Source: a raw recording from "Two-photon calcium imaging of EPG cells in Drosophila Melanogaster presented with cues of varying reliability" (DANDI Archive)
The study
The authors image EPG head-direction (compass) neurons in head-fixed Drosophila walking on an air-supported ball, with a visual stripe and/or wind as cues, and ask how cue reliability shapes the head-direction signal and how cues are combined and learned.

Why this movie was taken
It is one of many recordings in the collection, not chosen for what it shows. Adult female fly 63 (60D05/GCaMP7f) sees a bright stripe rotating in open loop, regardless of her turns; its speed, direction and position are not in the file. Two-photon view of EPG neurons in the protocerebral bridge, which runs across the frame; each half maps the full circle of directions. GCaMP7f brightens with calcium, a proxy for activity. Top: fluorescence. Bottom: rise above each pixel's 20th percentile in this clip, smoothed; leftover brain movement also shows. Each frame is the mean of 12 planes and 2 volumes, about 0.22 s apart, 0 to 29.88 s. Rigid in-plane motion correction; no bleaching correction; fixed contrast; possibly mirrored; no scale. Ball record: almost no turning until about 6 s, then turning, mostly in one direction with reversals, to -436 degrees at 27 s.

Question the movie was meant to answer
Where in the bridge is EPG activity while the stripe rotates, and does it change over time or with the fly's turning?

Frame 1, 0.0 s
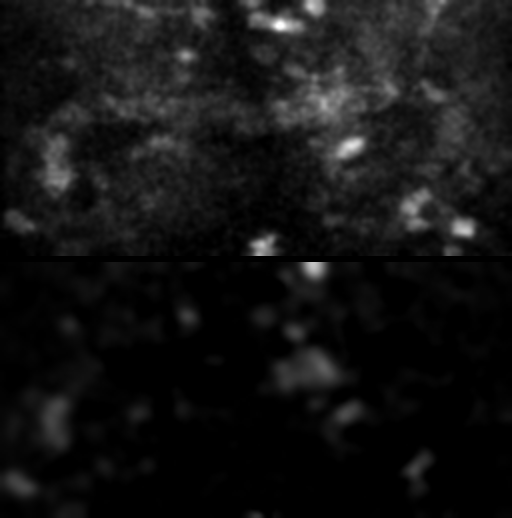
EPG neurons are the fly's compass cells. Each has dendrites in one wedge of the ring-shaped ellipsoid body and sends an axon to one glomerulus of the protocerebral bridge. In other work, local excitation and broad inhibition confine their activity to one bump on the ring, which turning signals push around and visual inputs, relayed by ring neurons, can anchor. Because each half of the bridge receives its own copy of the circle, one bump should appear there as two patches that shift together in the same direction. Here the stripe rotates regardless of the fly's turns, so visual and self-motion signals can disagree; the test is whether the patches move, and with which signal.

At the start, with the fly scarcely turning, EPG calcium is already raised in two places: the descending lateral limb of one half, and the medial part of the other half, just across the midline. Both are bright in fluorescence and stand above baseline, while much of the intervening arch is dim. That separation fits two copies of one heading, though one frame cannot prove it. The compact bright spots above and below the arch are probably cell bodies or neurites outside the bridge, or residual brain movement, so I would not read them as heading.

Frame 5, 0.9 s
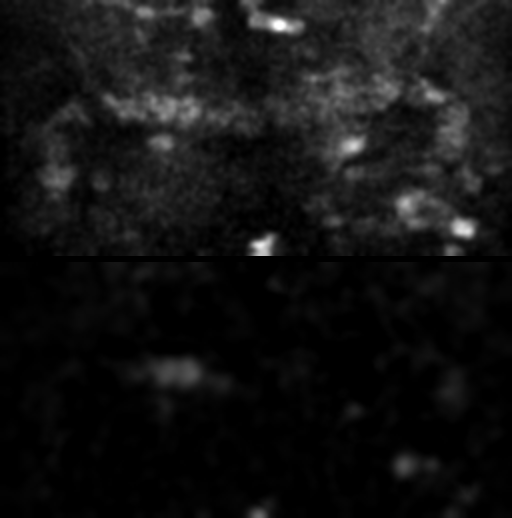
The compass signal relocates while the fly is scarcely turning. EPG calcium falls in the lateral limb of one half and in the medial part of the other, lingering to about 0.4 s. By 0.9 s it has risen along the middle-to-medial arch of the first half and, more weakly, in the opposite lateral limb. The two halves change together, supporting two copies of one heading.

The direction is less clear than the relocation. The two ends of each half are neighbours on the circle, so both copies may have stepped off one end of their half and wrapped round to the other. At about 0.7 s old and new sites are all only faintly active, so this could also be one bump fading as another forms; calcium lag and 0.22 s sampling could blur a fast sweep. With little self-motion drive, ring-neuron input from the stripe may have recruited the new EPG cells, but a spontaneous jump is possible because stripe position is unknown. Several compact spots outside the arch vanish after the first frame, so they were probably brain movement.

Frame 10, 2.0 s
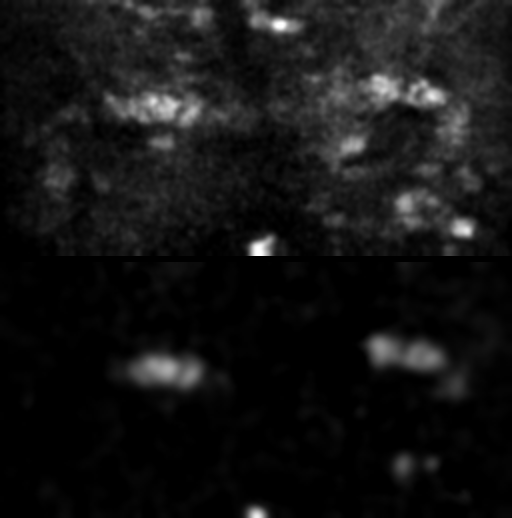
The compass signal strengthens and now slides, neighbour by neighbour, while the fly still barely turns. In the half that was active medially at 0 s and in its lateral limb by 0.9 s, EPG calcium spreads onto the adjoining arch by about 1.3 s, peaks there by 1.5 s, then recruits the next, more medial site, which is equally bright at 2.0 s as the limb fades. In the other half the patch brightens and shifts slightly away from the midline. The two copies again move in the same direction along the bridge, though not obviously by equal amounts.

This stepwise handover is what a ring attractor does when input pulls on one flank of its bump. With self-motion drive minimal, the rotating stripe, acting through ring neurons, is the likeliest source; spontaneous drift remains possible. Continuing the slide backward in time, the relocation before 0.9 s fits the same movement wrapping round the ends of each half.

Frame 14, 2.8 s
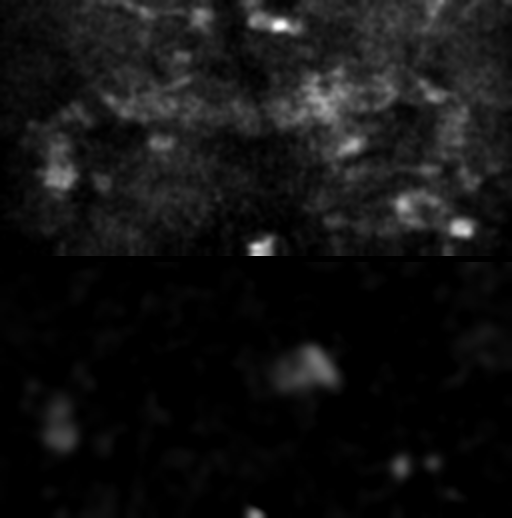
The bump comes back to about where it was at 0 s, though the fly is still scarcely turning. In the half that was handing activity from limb to arch, EPG calcium reaches the medial glomeruli by 2.2 s, alongside the old sites, and is mainly there by 2.6 s. In the other half the arch patch fades and the lateral limb rises from about 2.4 s, with little signal at the bend between. Both copies then hold until 2.8 s, dimmer than before.

This is close to the starting pattern, reached by same-direction steps, which strengthens the wrap-around reading of the first relocation. The cycle may not be complete, because the bump was just leaving these sites at 0.4 s and has only just arrived now; 2.6 s is a minimum for a full cycle. Circling without matching turns favours the rotating stripe over self-motion, though stripe position is needed to prove it. The dimming may mean a weakened bump, or just weaker labelling or sampling of these glomeruli.

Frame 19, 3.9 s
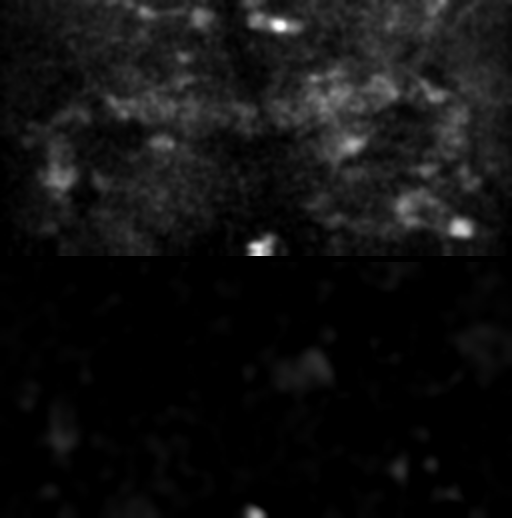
The compass signal stops moving and then fades where it stands, with the fly still barely turning. EPG calcium stays in the lateral limb of one half and the medial glomeruli of the other until about 3.5 s, then falls in both by 3.7 s and is barely above baseline at 3.9 s. No neighbouring site rises clearly as they dim, so this is a loss of amplitude rather than a handover.

The near-simultaneous fall fits two copies of one bump losing shared drive in the ring. The same glomeruli dim while bright structures outside the bridge hold steady, so weak labelling cannot explain it and a focus shift is unlikely. Visual drive may have weakened at this stripe position, or low locomotor drive may have let the bump sag; calcium decay would smooth either. A hold of about a second does not fit steady tracking of a rotating stripe, so I now regard the stripe-driven lap as less certain.

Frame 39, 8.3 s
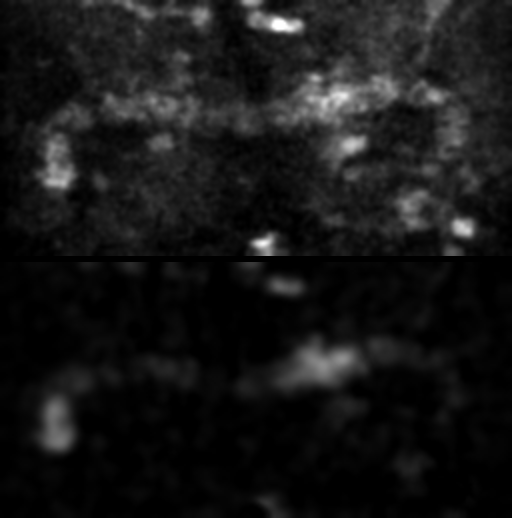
The bump reforms and makes another circuit in the same direction, then slows where it held before. EPG calcium returns faintly in one medial-to-middle arch at 4.6 s. By 5.5 s it is strong there and at the opposite arch and lateral bend. As the fly begins turning at about 6 s, the first patch has crept laterally while the second half shows old and new sites together. By 6.8 s the pair occupies a lateral limb and the opposite medial-to-middle arch, consistent with two copies handing over together.

This circuit began before the turning, so self-motion did not start it, and its arch-to-limb handover at 6.1 s comes 3.9 s after the one at 2.2 s. That regularity revives the stripe-driven reading I had doubted, though intrinsic drift remains possible.

The bump then stays near these sites to about 8.1 s. The fly has turned only about 20 degrees by 8 s, so this says little about self-motion integration. Calcium across the bridge is more than twice that at the same stage near 3 s; in other work EPG bump amplitude rises with rotational speed (PMC9729112). At 8.3 s the bump dims in place, with weak activity spreading along both arches.

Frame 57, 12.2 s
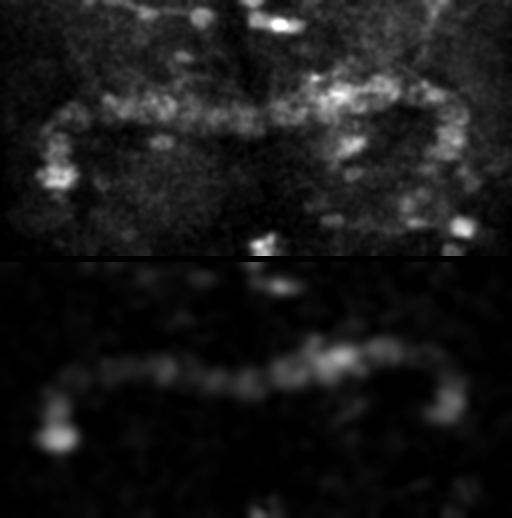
The compass signal briefly runs backward, then resumes. From 8.3 to 8.7 s EPG calcium drains from the lateral limb into the arch of the same half; in the other half it spreads outward from the medial to the middle arch before the bend and limb fill in. The midline glomeruli fall silent. Both copies have therefore probably retraced their last handover, about half the circle in roughly 0.6 s. They stay at the arches, brightening, until 9.8 s, then move in the original direction, regaining limb and medial arch by 10.5 s.

This happens during the fly's fastest turn, 104 degrees between 8 and 9 s. In other work, turn-sensitive PEN neurons move the EPG bump (PMC5440168), so self-motion probably overrode the visual pull here; a jump between attractor positions is possible, and it is one event. The bump then waits and rejoins the earlier rhythm, with its arch-to-limb handover at 10.0 s, 3.9 s after the last. That suggests an external cue, likely the stripe acting through ring neurons, recaptured it.

Calcium is also stronger bridge-wide from 8.9 s. The copies linger to 11.6 s; by 12.2 s the bump is weak and spread, with old sites, midline glomeruli and the opposite lateral limb all active, as it hands over across the ends of the map.

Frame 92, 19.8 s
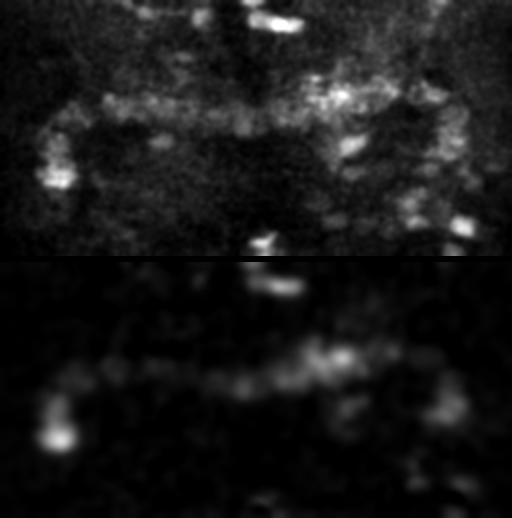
The compass bump keeps circling and returns to the weak, spread state of 12.2 s at both 15.9 and 19.8 s, so a lap takes just under 4 s. In the latest lap, EPG calcium rises in one medial arch and the opposite lateral limb by 16.4 s and peaks at 17.4 s in one middle arch and the opposite arch and bend. Through 17.9 s both copies hand over in the same direction as before, then linger from about 18.3 to 19.4 s in one lateral limb and the opposite medial arch.

That is roughly 90 degrees per second, whereas the ball record averages nearer 20. Self-motion therefore cannot set the pace, and rotating-stripe input through ring neurons is the best explanation, though an unseen stripe position leaves it inferred.

At 19.8 s the bump straddles the ends of the map, so much of the spread is geometry: its peaks drop, but calcium averaged over the bridge falls only by about a fifth between the strongest and weakest stages. The first passage through this stage was different, because calcium nearly vanished across the bridge from about 4.1 to 5.0 s, before the fly began to turn. That was a real loss of amplitude, perhaps from weak locomotor or visual drive.

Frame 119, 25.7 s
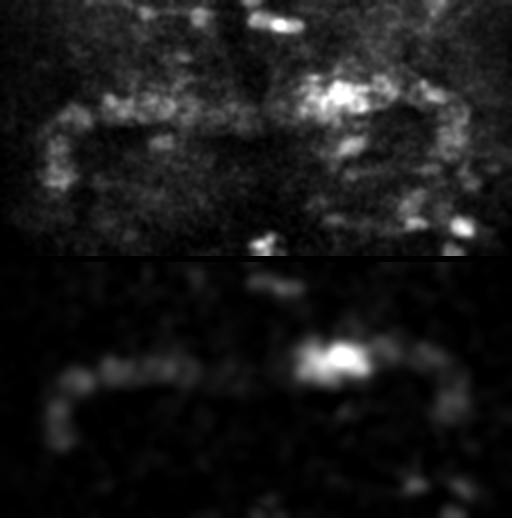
The compass keeps its lap time and direction, so the system is in the same regime as before. EPG calcium at 23.8 s again resembles 19.8 s, one lateral limb paired with the opposite medial arch, and 25.7 s repeats 21.8 s; both intervals are about 3.9 s. The fly's turning is irregular and sometimes reverses, yet the bump shows no reversal here. That further favours the rotating stripe, through ring neurons, as the pacemaker.

The uneven pace also repeats. Both copies creep slowly from about 22.2 to 23.8 s, weaken while crossing the ends of the map at 24.2 s, then strengthen and sweep along the arches by 25.3 s. Slowing always near the same heading suggests a consistent stripe-to-compass mapping, perhaps with a gap in stripe visibility.

At 25.7 s one copy is compact and strong in its medial arch, while the other is weak across arch and limb. It is probably caught mid-handover, with unequal labelling exaggerating the difference, rather than encoding a separate heading.

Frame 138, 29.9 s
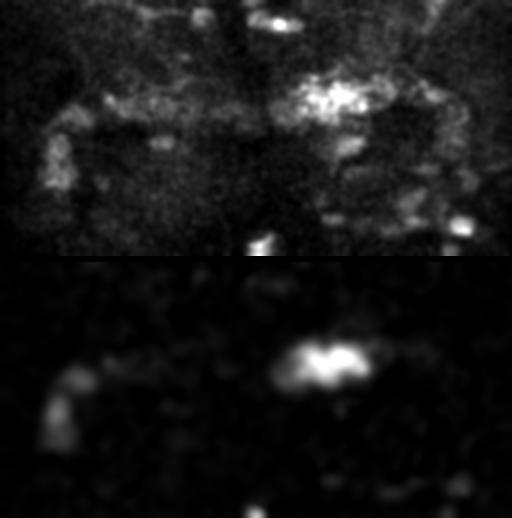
The compass completes another lap at the same pace and in the same direction. EPG calcium settles into one lateral limb and the opposite medial arch by 26.4 s, then creeps toward the limb's end and the midline by 27.0 s. At 27.9 s it is weak and spread, with both ends of each half active as the bump wraps around. By 28.6 s it is strong in one middle arch and the opposite arch and bend; it shifts only slightly by 29.2 s, then quickly reaches the bend and limb of the first half and the medial arch of the second by 29.9 s.

This is slightly past the 25.7 s stage, as a 3.9 s lap predicts. The unequal copies recur at this stage, supporting handover plus uneven labelling over separate headings.

From about 9.6 to 27 s the bump circled roughly four and a half times, always in one direction, while the fly made about three-quarters of a net turn. The rotating stripe, through ring neurons, remains the likeliest driver, and turning has no clear effect on position in this stretch.

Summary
EPG neurons carry the fly's heading as one bump of activity on the ellipsoid body ring, copied into each half of the protocerebral bridge. Here two patches of raised calcium moved together, from lateral to medial in one half and from medial to lateral in the other, each wrapping round the ends of its half. At 0 s they occupied one lateral limb and the opposite medial glomeruli, at 2.0 s both arches, and by 2.6 s a pairing like the first, where they lingered.

One medial site switches on near 2.2, 6.1, 10.0, 13.9, 17.7, 21.5, 25.4 and 29.3 s, about every 3.9 s. Calcium was low at first, nearly vanished across the bridge at 4.1–5.0 s, and was two to three times stronger after turning began. Between 8.3 and 8.7 s, in the fly's fastest turn, both copies probably ran backward from limb and medial arch to the arches, waited there, and rejoined the rhythm by 9.8 s. Every later wrap (12.2, 15.9, 19.8, 24.2, 27.9 s) went forward, with the bump spread over both ends of the map. Rotating-stripe input through ring neurons, combined with handover between neighbours, is the likeliest driver.

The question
EPG activity sits in paired patches that circle the whole bridge, about once every 3.9 s, in one direction except near 8.5 s. The movie shows this clearly. The rhythm is the same before and after turning begins near 6 s. One lap is roughly 90 degrees per second, against about 20 for the fly, so turning does not set the pace. In four other open-loop recordings the activity pattern repeats at about 1.9 s (two) or 17.5 s (two), with one fly giving both, which suggests that the stripe's speed sets the rate.

Turning may matter in two ways: the one reversal coincides with a 104 degree turn in one second, and bump amplitude rises as turning starts. After 10 s the bump's timing shows no relation to turning. The answer on the cause is partial, because without stripe position I can infer, but not prove, that the bump follows the stripe.

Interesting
1. The bump moves backward about half the circle at 8.3–8.7 s: arches light before the far limb, and the midline goes dark, unlike later wraps. Self-motion may briefly have beaten the visual cue, which then recaptured the bump. Fairly confident in the path, low in the cause: it is one event, a fast jump is possible, and the ball was sampled once a second. Compare fast turns with and against the stripe, using finer ball data.

2. Calcium rises across the bridge in two steps, near 6.5 and 8.7 s, then stays high. In other work bump amplitude grows with rotational speed (PMC9729112), so movement may raise gain. Moderate confidence in the rise, low in the cause: it is one transition, and some structures outside the bridge also brighten by about a quarter to a third, so focus could contribute. Compare many walking bouts at matched stripe positions, with a calcium-insensitive reference.

3. The bump progresses unevenly: the medial site is active for roughly 2.2–2.5 s of each lap, and the bump creeps before wrapping. Visual input may be uneven around the ring, or the stripe may pass through an arena gap. Confident in the pattern, unsure of its source. Align it to stripe position, repeat with reversed rotation, and image the ellipsoid body.

